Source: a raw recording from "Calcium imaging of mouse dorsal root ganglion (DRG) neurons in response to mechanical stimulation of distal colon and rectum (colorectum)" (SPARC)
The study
The authors record DRG neurons ex vivo, with the ganglion still connected to the distal colon and rectum, to characterise responses to mechanical stimuli (distension, mucosal shear) and to chemical ones (acidic hypertonic solution, inflammatory soup), and to map responding neurons across thoracolumbar and lumbosacral ganglia.

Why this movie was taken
It is one of many recordings, not chosen for its content. It shows the L1 ganglion of a male, 23-week mouse in the zymosan group (treatment not explained in the record). VGLUT2 sensory neurons express GCaMP6f, brighter when calcium rises. The stimulus, read from the file name, is fluid flow along the colorectal lining; onset times are not recorded. Only a small share of the ganglion's neurons serve the colon. Top: widefield fluorescence, reduced in size. Bottom: the same field aligned, showing local rise over baseline relative to surroundings (black none, white 4%), lightly smoothed; it hides field-wide changes, and focus shifts, movement, debris or dust can light it up. 175 frames, 0 to 34.8 s, about 0.2 s apart; one in 12 of 2100 was kept, so brief events can be missed. Scale not recorded.

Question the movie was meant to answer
Does calcium change in any neurons of this ganglion during the shear recording, and if so where and when?

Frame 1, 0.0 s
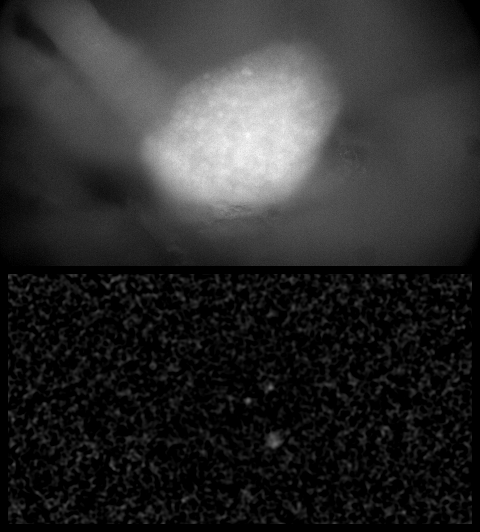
The L1 ganglion holds the packed cell bodies of sensory neurons, each with one axon that splits into a branch toward peripheral tissue and a branch toward the spinal cord. The bundle leaving one end of the ganglion is probably its nerve or root. A few of these neurons should reach the colon, in L1 mainly through the splanchnic nerves. Fluid shear would deform their endings in the gut wall and open mechanically gated channels. From other work, the resulting spikes can invade the soma and open voltage-gated calcium channels, which GCaMP6f reports as a fast rise and a slower decay. The recording asks which somata, if any, do this.

At the start most of the ganglion is at rest: its mottled glow is the baseline GCaMP6f of many VGLUT2 somata, with out-of-focus cells adding haze. Three places within the ganglion already sit slightly above baseline, two compact, soma-sized spots near the centre and a broader one closer to the edge opposite the nerve-like bundle. They may be neurons firing spontaneously or recovering from earlier activity, the broad one perhaps a larger or deeper cell. One frame cannot separate this from slight movement or focus drift, nor tie it to shear, whose onset is unknown.

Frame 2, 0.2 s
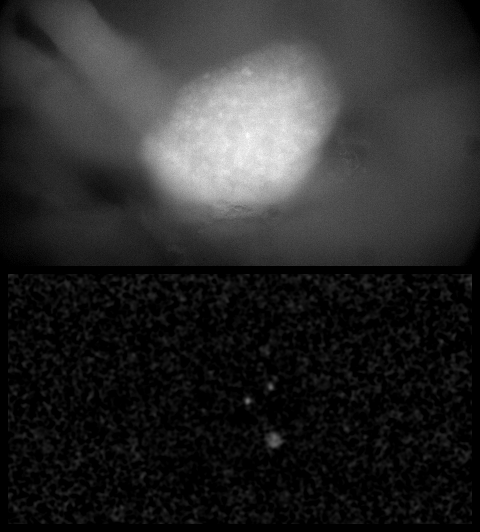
No additional neuron has clearly switched on over this 0.2 s, and the rest of the ganglion stays at resting calcium. The same three sites remain slightly above baseline in the same places. They stand out better mainly because the grain across the whole field, including outside the ganglion, has dropped, so their clearer appearance is not good evidence that calcium is still climbing.

Their persistence makes random pixel noise an unlikely cause. If they are neurons, their calcium is being held up or is clearing too slowly to see yet. From other work, GCaMP6f signals in sensory somata take from a few tenths of a second to seconds to fall, because calcium must be pumped out or taken into stores and the indicator must release it. Sustained firing, recovery from earlier spikes and a small focus offset therefore all remain possible, and a link to shear is still untested.

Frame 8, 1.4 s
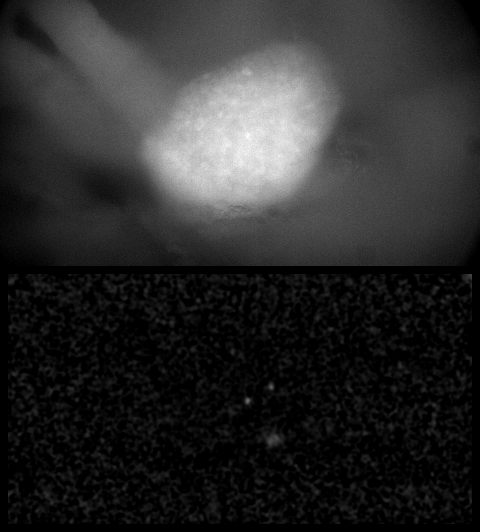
The cell or cells behind the broader site are probably clearing calcium: its signal fades gradually over this 1.2 s, while the two compact spots near the centre hold roughly steady. A slow one-way fall is what a sensory soma should show once firing stops or slows, as pumps and stores remove calcium and GCaMP6f releases it. If so, the rise came before or at the very start of the recording, and we are seeing only its tail. The blurred outline suggests a soma below the focal plane, or several neighbouring ones.

The different time courses argue against one uniform shift of the ganglion, but a local change in depth could still dim the broad site. One compact spot coincides with a small bright point in the raw image, which could be a calcium-loaded soma or a bright feature sensitive to slight movement. No additional neuron has switched on, so nothing yet looks like a shear response beginning.

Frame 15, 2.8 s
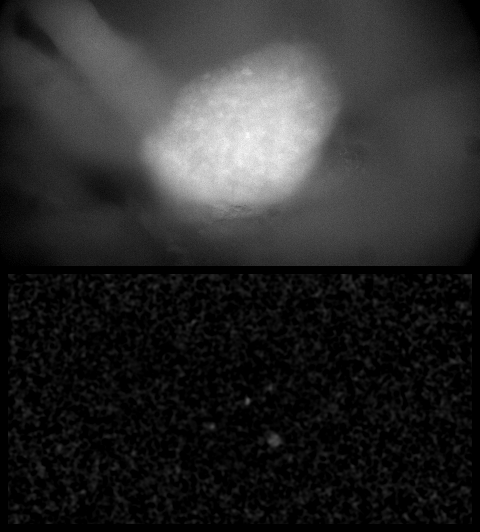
A further neuron, in the half of the ganglion nearer the nerve-like bundle, has probably begun to raise its calcium. A compact, soma-sized spot absent through 2.2 s appears by 2.6 s and persists in the same place at 2.8 s. If real, a spike or short burst has probably opened voltage-gated calcium channels in this soma, and GCaMP6f is reporting the entry. It is faint, but the ganglion does not measurably move sideways in this interval; a lone cell could be firing spontaneously or be an early shear responder.

The compact site farther from the nerve-like bundle has faded to about half, smoothly and without a rebound, as expected if its neuron is clearing calcium, while its central neighbour weakens less. The broad site has not kept falling and looks slightly more compact, so my reading of a simple decay tail there now looks too strong: renewed firing or a focus change could hold it up. These differing courses argue against one ganglion-wide response.

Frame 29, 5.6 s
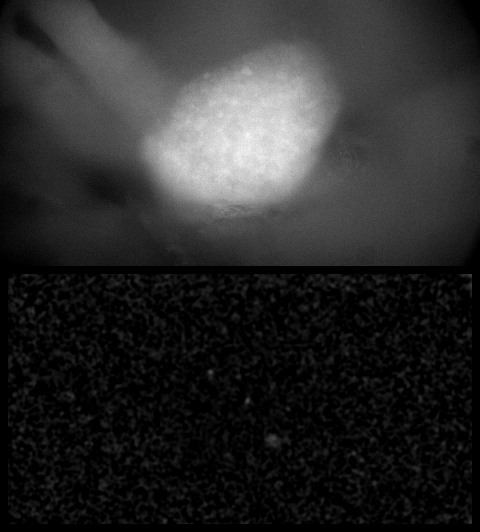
The neuron that brightened at 2.6 s, in the half nearer the nerve-like bundle, probably fired twice. Its signal peaks near 2.7 s, drops to background by 3.2 s, peaks again in the same place at 3.8 s and is gone by 4.6 s, each rise about 2%. In a similar preparation, single spikes usually raise somatic GCaMP6f by more than 3% and it recovers in 1 to 2 s (PMC6513768), so one or a few spikes diluted by out-of-focus haze would suit these small, brief events.

The neuron or neurons behind the broad site lose most of their signal by 4.6 s and regain it by 5.6 s. A pause in firing with calcium clearance, then new spikes, would give this course. The ganglion makes one very small sideways step near 5.5 s, but the recovery had already begun, and the raw texture does not soften measurably; a local change in depth is still possible.

The central compact site declines only slowly, without a transient. A new compact spot nearer the bundle is just rising at 5.6 s, as the step occurs, so it cannot yet be judged. No coordinated shear response is evident.

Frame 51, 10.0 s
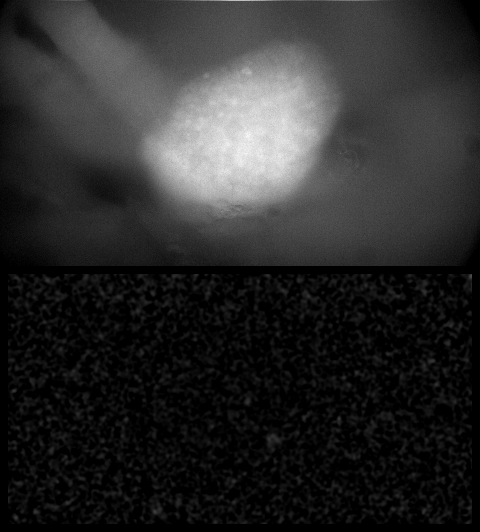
A neuron near the ganglion's edge on the side of the nerve-like bundle probably fires two short bursts. Its compact signal, just appearing at 5.6 s, peaks at 6.0 s with a rise of nearly 3%, is back near baseline by 6.8 s, and rises again in the same place to about 2% near 7.7 s before fading by 8.4 s. Calcium entry during a few spikes and clearance within about a second would give each pulse. The small sideways step of the ganglion near 5.5 s cannot explain them, because the ganglion then holds its new position while the spot falls and rises again.

The neuron or neurons behind the broad site show another, shallower dip and return: the signal is strong near 6.4 s, reduced by about half at 7.6 s, back by 8.6 to 9.2 s and weaker at 10.0 s. Repeated bursts could produce this, but so could slow local movement in depth, and the blurred site is the one most open to that doubt. The central site keeps fading slowly. The three courses agree only weakly, which does not favour one common optical cause. Nothing here is tied to shear, whose onset is unknown.

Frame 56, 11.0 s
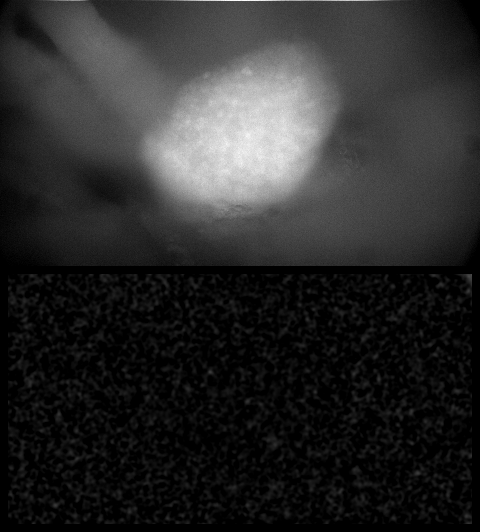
The neuron near the bundle-side edge that pulsed near 6.0 and 7.7 s probably fired again. Its compact spot is faint at 10.4 s, clear at 10.6 and 10.8 s and fading at 11.0 s, in the same place as before. The rise of about 2% is smaller than the pulse at 6.0 s, so this probably reflects one or a few spikes opening voltage-gated calcium channels, followed by prompt clearance.

Return to one fixed, soma-sized place makes a neuron more likely than chance noise or drifting debris. The broad and central sites hold nearly steady while this spot rises, and the ganglion does not measurably move, so a shared rocking explains the event poorly; a local change in depth cannot be ruled out. Intermittent firing in a single cell could be spontaneous or a weak response to shear, and no other soma clearly joins it.

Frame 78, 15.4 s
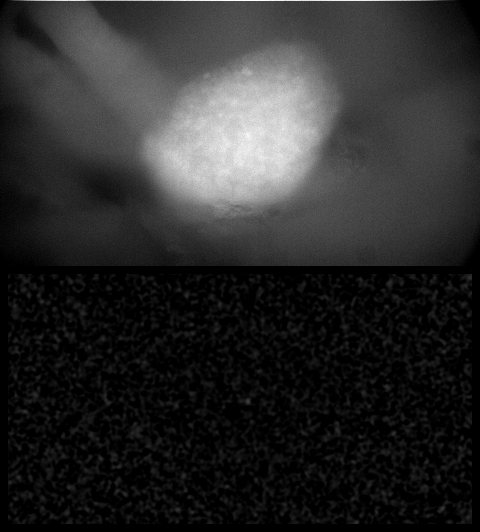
Two neurons in the half of the ganglion away from the nerve-like bundle probably begin firing together near 11.2 s. The one on the same flank as the broad site rises about 3% by 11.5 s, sags, peaks again at 12.4 s and is back near baseline by about 13.2 s; two short bursts with partial clearance between them would give this double peak. The other, on the opposite flank, rises nearly 3% from 11.2 to 12.2 s, falls by 12.6 s and brightens once more, to about 2%, near 14.8 s. Clearance within about a second suits a small calcium load; in a similar preparation GCaMP6f recovers from single spikes in 1 to 2 s (PMC6513768).

Their shared onset could mean a common input, possibly shear, or two intermittently active cells coinciding. The ganglion shows no sideways jump then, so movement is a poor explanation. The bundle-side neuron last seen at 10.8 s may give one weaker pulse near 13.4 s. The broad site sinks into the background, and the central site continues its slow fade. Most somata stay at resting calcium.

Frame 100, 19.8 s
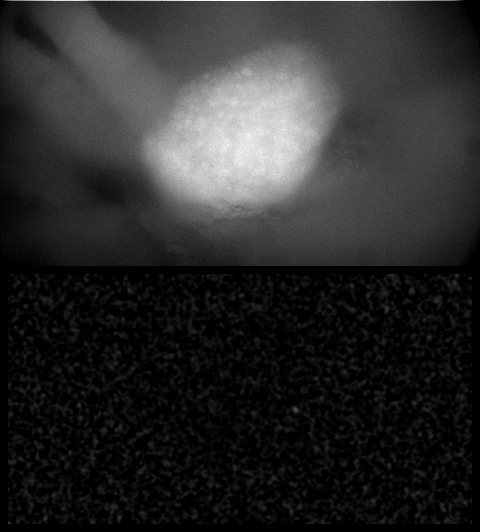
The far-half neuron on the broad site's flank, which fired near 11.5 and 12.4 s, probably fires a stronger burst and then a smaller one. Its compact signal is absent at 16.4 s, visible from 16.8 s, strongest at 17.6 s at about 4%, and down to a third by 18.6 s. It then rises again to about half its peak at 19.0 to 19.2 s and is still there at 19.8 s. Fast entry through voltage-gated channels followed by pumping and storage explains the first rise and fall; the rebound needs new spikes, because clearance alone would not raise calcium again.

The neuron in the bundle-side half that rose at 2.7 and 3.8 s probably fires too: its spot returns in the same place from 16.6 to 17.2 s, with its largest rise so far, nearly 3%. The far-half neuron on the opposite flank may brighten weakly around 17.2 s. The central site fades toward background.

The raw ganglion hardly moves, so a shared shift explains these events poorly. Firing spread over a few separate cells could include responses to shear, but these cells also fired earlier, which fits ongoing intermittent activity equally well.

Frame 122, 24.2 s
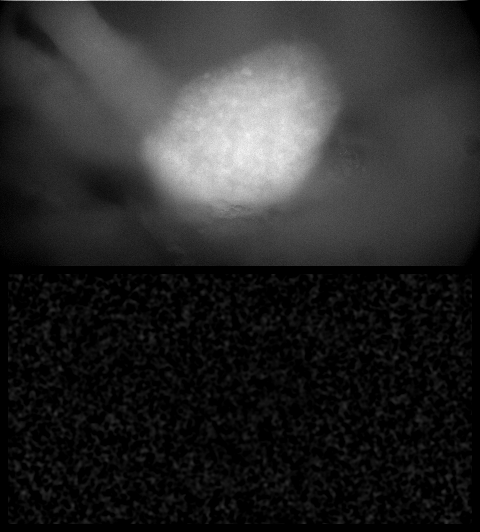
The neuron that fired near 17.6 and 19.1 s finishes clearing its calcium, and the ganglion then goes quiet. Its compact signal steps down from 19.8 to 20.0 s, holds a low shoulder until about 20.8 s and is lost in the background by about 21.6 s; it does not return by 24.2 s. From the second rise the fall takes about 2.5 s, with a shoulder that could hide one or two more spikes. Pumps and stores removing a modest calcium load after spiking stops would give this course, and the whole episode from 17.6 s lasts about 4 s because the neuron fired more than once.

No other soma shows a lasting rise; small flickers at the bundle-side sites near 21.3 and 22.9 s stay close to the noise. The broad and central sites remain at background. If shear was flowing now, no neuron in view kept firing strongly enough to hold its calcium up. The burst could come from a rapidly adapting afferent or be spontaneous; without an onset time, this silence cannot decide.

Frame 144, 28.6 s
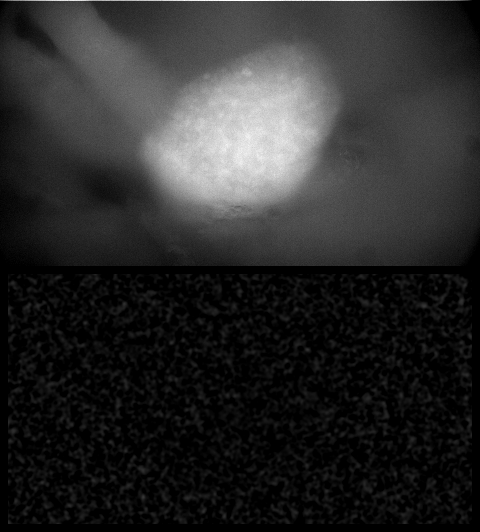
One neuron on the flank opposite the broad site probably fires a spike or very short burst, while most of the ganglion stays at resting calcium. A compact spot is absent at 26.0 s, rises to about 2.4% by 26.6 to 26.8 s, is fading at 27.2 s and is lost by 27.6 s. Calcium entry through voltage-gated channels followed by clearance within about a second would give this order, and a smaller load than in the 17.6 s burst would explain the quicker disappearance.

The event stands clearly above the noise inside the ganglion; fainter specks outside it are expected, because the dim surroundings are noisier in relative terms. A faint short streak beside the spot could be the cell's process or a neighbour, but it barely exceeds noise. The ganglion makes a second very small sideways step near 27.4 s, after this rise had peaked, so that step did not cause it.

The 17.6 s neuron does not fire detectably here, and no group of somata rises together. Any shear now would be leaving most visible neurons silent, or firing too little for GCaMP6f to show.

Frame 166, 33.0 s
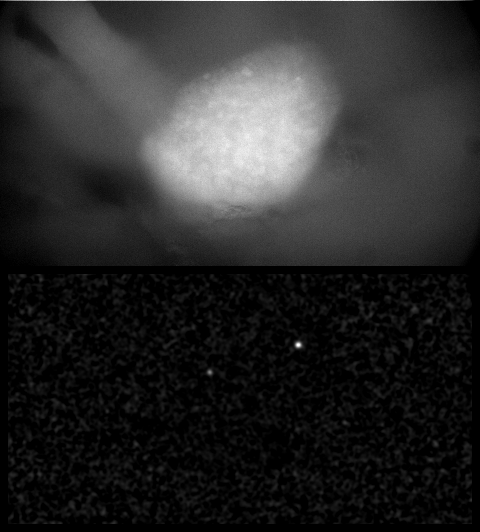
Three neurons probably fire in this interval, two of them very strongly. First, the far-half neuron on the broad site's flank, last active near 17.6 to 20.8 s, gives a brief pulse of about 2% from 29.2 to 30.0 s. Then two others start within about 0.4 s of each other, near 30.2 to 30.6 s: the far-half neuron on the opposite flank and the neuron near the bundle-side edge. Both climb in two steps. The far-half cell reaches a first peak at 31.6 s, dips at 32.2 s and is highest from 32.8 s at about 7.5%; the bundle-side cell steps up at 31.4 s, dips, peaks at 32.4 s at about 7% and has fallen by half at 33.0 s.

Calcium entry during successive bursts, with partial clearance between them, would explain this. Their opposite changes after 32.4 s and an unmoving ganglion argue against shared rocking, and the far-half cell now shows as a bright point in the raw image.

The near-simultaneous start suggests a common drive, possibly shear reaching colon afferents. However, both cells had already given smaller transients, so two intermittently active cells coinciding by chance is also plausible. The remaining somata show no comparable rise.

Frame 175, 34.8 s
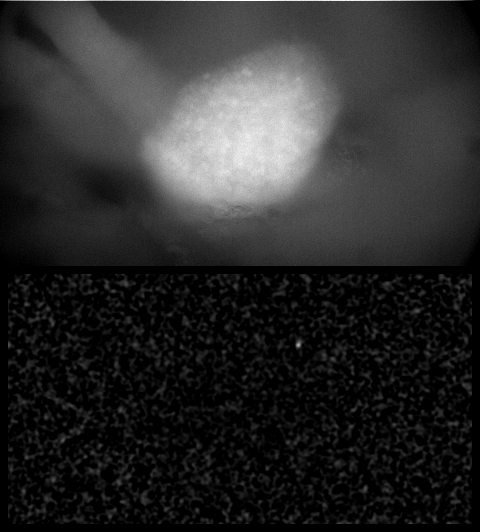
Both recently active neurons are now clearing calcium, which supports the reading that each had fired. The cell near the bundle-side edge is weaker at 33.2 s and lost by 33.6 s, about 1.2 s after its peak. The far-half cell stays near its maximum until about 33.8 s, so it probably kept firing, then begins to fall; at 34.8 s it still holds roughly two thirds of its peak rise. Pumps and stores removing calcium once spiking stops or slows would give these falls; the later decline in the second cell fits its longer burst and probably larger load. Stronger grain across the whole field makes the very last level less certain. The ganglion stays in place and its other bright points barely change, so a shared movement is unlikely.

No further soma joins, and the recording ends well before the brighter cell recovers. Calcium therefore very probably rose in these two neurons from about 30.4 s. Brief firing in a few somata would fit sparse colon afferents answering shear, but both cells had fired before, and without an onset time or a traced colon projection spontaneous firing remains at least as likely.

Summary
The L1 ganglion houses sensory somata whose axons reach peripheral tissue and spinal cord. A few should serve the colon, where shear can open mechanically gated channels. From other work, spikes reaching the soma open voltage-gated calcium channels, which GCaMP6f reports before pumps and stores clear the calcium, in 1 to 2 s after single spikes (PMC6513768).

Most somata showed no local rise. Three sites began raised: one compact site halved by about 3 s and faded smoothly, the central one faded over some 20 s, and the broad one waxed and waned before reaching background by about 13 s. Five compact sites then gave transients, three of them repeatedly in the same place. A bundle-side edge neuron pulsed near 6.0, 7.7 and 10.7 s. A second bundle-side neuron rose near 2.7, 3.8 and 16.7 s. A far-half neuron on the broad site's flank fired near 11.5, 12.4, 17.6, 19.1 and 29.6 s. Another far-half neuron, on the opposite flank, rose near 11.4 and 14.8 s. A fifth neuron, on that same flank, rose once near 26.7 s.

The largest events came last: from about 30.4 s the edge neuron climbed to about 7%, peaking at 32.4 s and lost by 33.6 s, while the opposite-flank far-half neuron reached about 7.5% from 32.8 to 33.8 s and still held two thirds of that at the end.

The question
Partly answered: yes, calcium very probably changed in three neurons and probably in two more. Very probable are the bundle-side edge neuron (5.6 to 11 s; 30.4 to 33.4 s), the far-half neuron on the broad site's flank (11.2 to 13 s; 16.8 to 21.4 s; 29.2 to 30 s) and the far-half neuron on the opposite flank (11.2 to 12.4 s; 30.4 s to the end). Probable are the second bundle-side neuron and the one at 26.7 s. The broad and central sites are uncertain. No ganglion-wide rise occurred either: mean brightness fell slowly by about 2 to 3%, as did the surroundings. The ganglion moved only in two very small steps near 5.5 and 27.4 s, which do not match the transients.

The movie cannot say whether shear caused any rise. Against a shear-specific response, the same five sites also brighten in a separate distension recording of this ganglion, and in two distension recordings some are active in the first 7 s, before the tissue visibly moves. Ongoing intermittent firing is therefore at least as likely.

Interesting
1. Two distant neurons start almost together near 30.4 s, yet before 30 s their signals were unrelated; another pair started together near 11.2 s. They could share a colonic input and adapt differently, or coincide because each fires intermittently. I am fairly sure of the rises and unsure of a shared cause. Repeated, time-stamped shear with retrograde colon tracing would test this.

2. The central compact site is a bright point in the raw image that loses about 3% over some 20 s, while equally bright points do not, so simple bleaching is unlikely. A soma may have been clearing a large calcium load from before the recording, or slowly leaving focus. Confidence is low. The neighbouring compact site is a better case for clearance, because it gives large, slowly decaying rises in a distension recording. A longer baseline with a calcium-insensitive reference dye would separate these.

3. The broad site, over twice as wide as the others, dips near 4.6 and 7.6 s without any matching sideways movement. This could be repeated bursting of a deep cell or local movement in depth; I cannot choose. Blocking spikes with tetrodotoxin plus a blocker of resistant sodium channels, and separately stopping perfusion, while imaging several depths would help.

